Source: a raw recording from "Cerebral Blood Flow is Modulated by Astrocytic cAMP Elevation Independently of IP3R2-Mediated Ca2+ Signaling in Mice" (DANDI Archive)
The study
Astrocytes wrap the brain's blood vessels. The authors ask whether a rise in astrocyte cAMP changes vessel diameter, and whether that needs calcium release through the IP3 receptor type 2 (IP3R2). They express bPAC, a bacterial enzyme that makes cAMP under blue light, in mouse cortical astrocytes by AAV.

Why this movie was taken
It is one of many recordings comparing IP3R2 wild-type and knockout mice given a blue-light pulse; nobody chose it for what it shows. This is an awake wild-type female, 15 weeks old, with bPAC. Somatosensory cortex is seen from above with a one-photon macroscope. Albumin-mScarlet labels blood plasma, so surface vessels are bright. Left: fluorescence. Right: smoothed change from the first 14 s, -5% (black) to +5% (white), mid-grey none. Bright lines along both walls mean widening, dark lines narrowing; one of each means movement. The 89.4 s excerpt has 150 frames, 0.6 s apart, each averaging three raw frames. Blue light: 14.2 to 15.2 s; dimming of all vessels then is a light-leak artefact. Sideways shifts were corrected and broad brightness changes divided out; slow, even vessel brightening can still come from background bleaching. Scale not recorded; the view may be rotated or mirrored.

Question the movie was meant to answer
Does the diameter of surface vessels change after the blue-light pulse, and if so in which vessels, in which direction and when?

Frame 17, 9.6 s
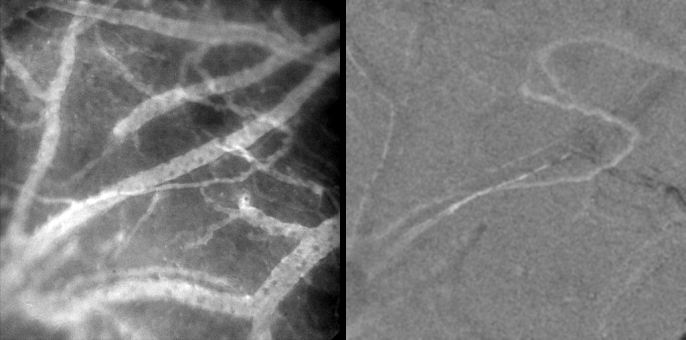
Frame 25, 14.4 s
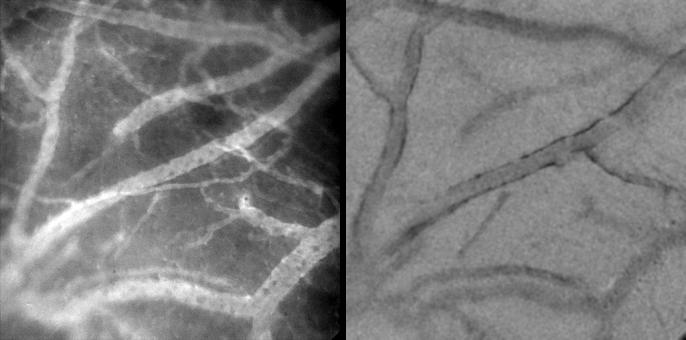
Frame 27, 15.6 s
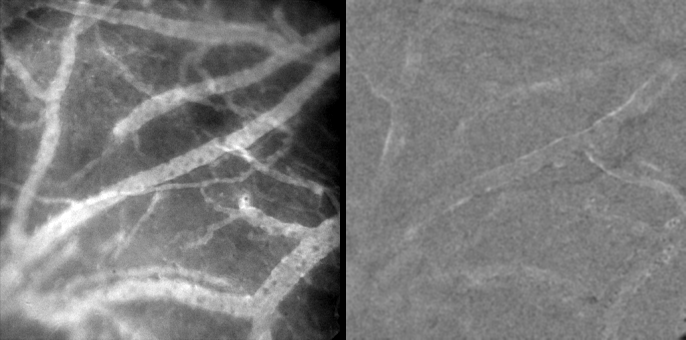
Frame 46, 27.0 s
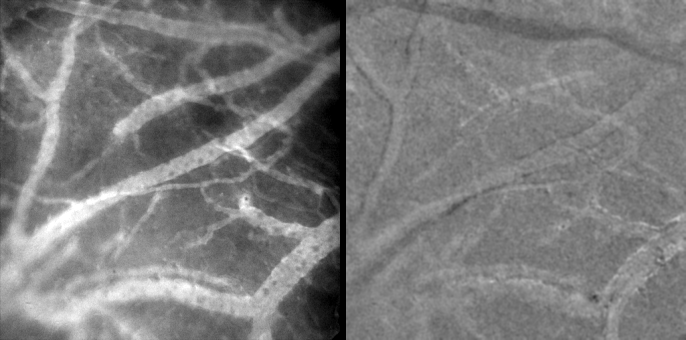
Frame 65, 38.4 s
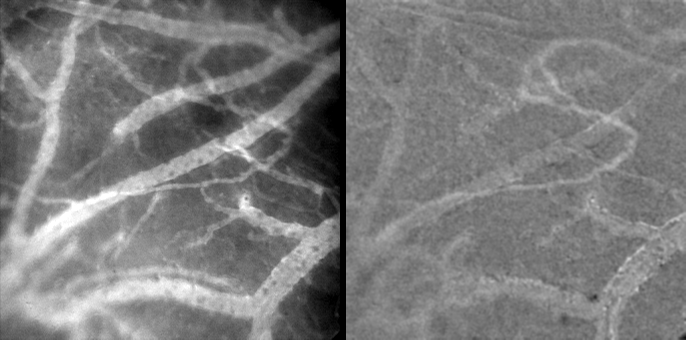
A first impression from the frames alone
The probable arteriole's filling episodes become longer, and finally stronger, late after the blue-light pulse. Seen: brightenings at 9.6 and 12.6 s last about 1-2 s. Those at 25, 38, 45 and 48 s are also brief. From about 52 s they last 5-7 s (52-58, 65-72, 82-88 s), and the last is the strongest. The vessel returns to rest each time, so no new calibre is set. Inference: astrocyte cAMP might change the gain or duration of vasomotion instead of resting diameter, an effect that averaging over trials would hide. Arousal drift, chance or a changing plasma fraction are at least as likely, because the baseline is only 14 s and the vessel's profile did not measurably broaden.

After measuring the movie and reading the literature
A small brain vessel's brightenings lengthen late
In one awake mouse, a small winding brain-surface vessel brightens in brief spells that usually travel along it in under a second without visible widening; three late spells looked longer, but slow drift explains part of that and nothing ties it to the light pulse.

What cannot be tested comes first. No bPAC-free movie, no-light movie, behaviour trace or repeated trial was available, so the cause of any late change is untested. The claim concerns one vessel in one recording.

The winding vessel does brighten along its whole length in episodes, with all stretches rising together (r 0.49-0.88). At one threshold, nine of nine episodes before 50 s last 0.6-1.8 s and three of four afterwards last 6.6-7.2 s; only the last is clearly stronger (1.38% against at most 1.0%). Contrast in the unsubtracted panel agrees. But a fixed threshold on a slowly rising signal stretches late episodes. Detrended, they last 4.8, 3.6 and 6.0 s and the surrogate test gives p=0.15 (raw 0.039, high-passed 0.006). The same thresholding gives long late episodes in 59 of 76 other vessel patches here, against 15 early. The 82-88 s episode survives every treatment. The lengthening is therefore partly confirmed.

The episodes travel. The far loops lag the trunk end by about 0.6 s, before the pulse as well as after; 9 of 12 episodes show 0.49-0.91 s and three do not. Contrast rises 15-20% in bright frames without broadening, although an artificial 3% widening of the averaged profile is recovered by the same fit. That argues against wall vasomotion. I infer that plasma-rich blood, or flow that alters red-cell content, is carried along an arteriole; flow was not measured. Cautions: the delay equals one frame interval, and two of five control paths also show ordered, smaller lags. Clear travel was seen in hand-picked vessels in two of five other movies, one a knockout, and was absent in two.

Nothing links the late change to cAMP. It begins about 37 s after light, and typical vessels in all six movies show no rise in persistence. In favour of something unusual, after high-pass only 1 of 76 other patches here and 0 of 429 elsewhere match this path, but the path was chosen for that behaviour. Late in the clip its signal falls when the larger trunks widen (r -0.50, absent earlier), so a change of arousal is a sufficient but untested account. Knockouts also carry bPAC and received light, so they do not exclude cAMP.

Averaging three raw frames could blur short episodes but should not create an ordered delay in one vessel. Dividing out broad brightness leaves slow vessel drift, and taking 450 of 1600 raw frames leaves a 14 s baseline; both could produce the apparent lengthening.

The nearest opened paper, PMC10487464, found no change in arteriole diameter or its variability after astrocyte Gq stimulation; PMC12361817 reports spontaneous vasomotion alternating over about 85 s. Travelling plasma-label brightness is what I did not find in print. The source paper itself could not be read.

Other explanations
1. A late change of arousal or behaviour: about 22% for the lengthening. For: trunk-widening events cluster after 38 s and the vessel's signal falls when trunks widen late (r -0.50; -0.08 and 0.05 earlier). Against: no behaviour trace, and most vessels show no change in persistence.
2. Astrocyte cAMP lengthens or strengthens the episodes: about 5%. For: it follows the pulse and is rare among other patches. Against: it starts about 37 s after light, median patch autocorrelation change is -0.01 in this movie and 0.01 in the same mouse's second field. Not excluded: all movies carry bPAC and received light.
3. Measurement drift alone makes the long episodes: about 8%, and it contributes in any case. For: with the same thresholding, late episodes of 5 s or more occur in 59 of 76 other patches here against 15 of 76 early; detrended p=0.15. Against: high-pass p=0.006, and the 82-88 s episode survives every treatment.
4. Wall vasomotion causes the brightenings: about 5%. Against: no widening, where a 3% widening would have been detected in the average profile. For: vessel only 4-8 px wide, and the control is a synthetic stretch of the profile, not a real dilation.
5. Focus or movement: about 3%. Correlation with sharpness 0.36 and with frame difference -0.19.

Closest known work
PMC10487464 (opened, passages) is nearest. Same: albumin-mScarlet, thinned-skull macroscope, awake mice, blue light on astrocytes. Differs: Optoα1AR instead of bPAC; it measured thresholded arteriole diameter. Mean diameter and coefficient of variation over 10 min did not change after stimulation.
PMC12361817 (opened, passages): laser speckle in awake mice; vasomotion and flowmotion alternate in high and low periods of about 83-86 s, with a 0.33±0.58 s artery-to-vein delay. Differs: flow index, no plasma brightness, no cAMP.
PMC9606131 (opened, passages): introduces the plasma label; the searched words turned up no lumen-brightness fluctuations.
PMC7481125 (abstract only): stimulus-evoked retrograde dilation of pial arteries.
Left as new: plasma-label brightness travelling along single surface vessels without broadening in this preparation. The late lengthening is not established as new.

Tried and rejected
Movement or focus as source of the episodes: unlikely; the diagonal trunk's wall, a control path, has a lag span of only -0.10 s.
Late change in all vessels: rejected; median patch autocorrelation change -0.28 to 0.08 over six movies.
Linear lag as proof of travel by itself: rejected, since two control paths also give high correlation with smaller spans.
Late long episodes elsewhere (412: 6.6 s at 69.6 s; KO 429: 7.8 s at 82.2 s) as true replicates: rejected, since raw thresholding under drift makes late long episodes common in most movies.
Change of travel time after light: none found, but the pre-pulse window is only 23 frames, with a secondary peak.
Travel in the large diagonal vessel of 402: not shown, r 0.25.
Whether the lowest bright stretch is a separate vessel or a stream within the trunk: not resolved.

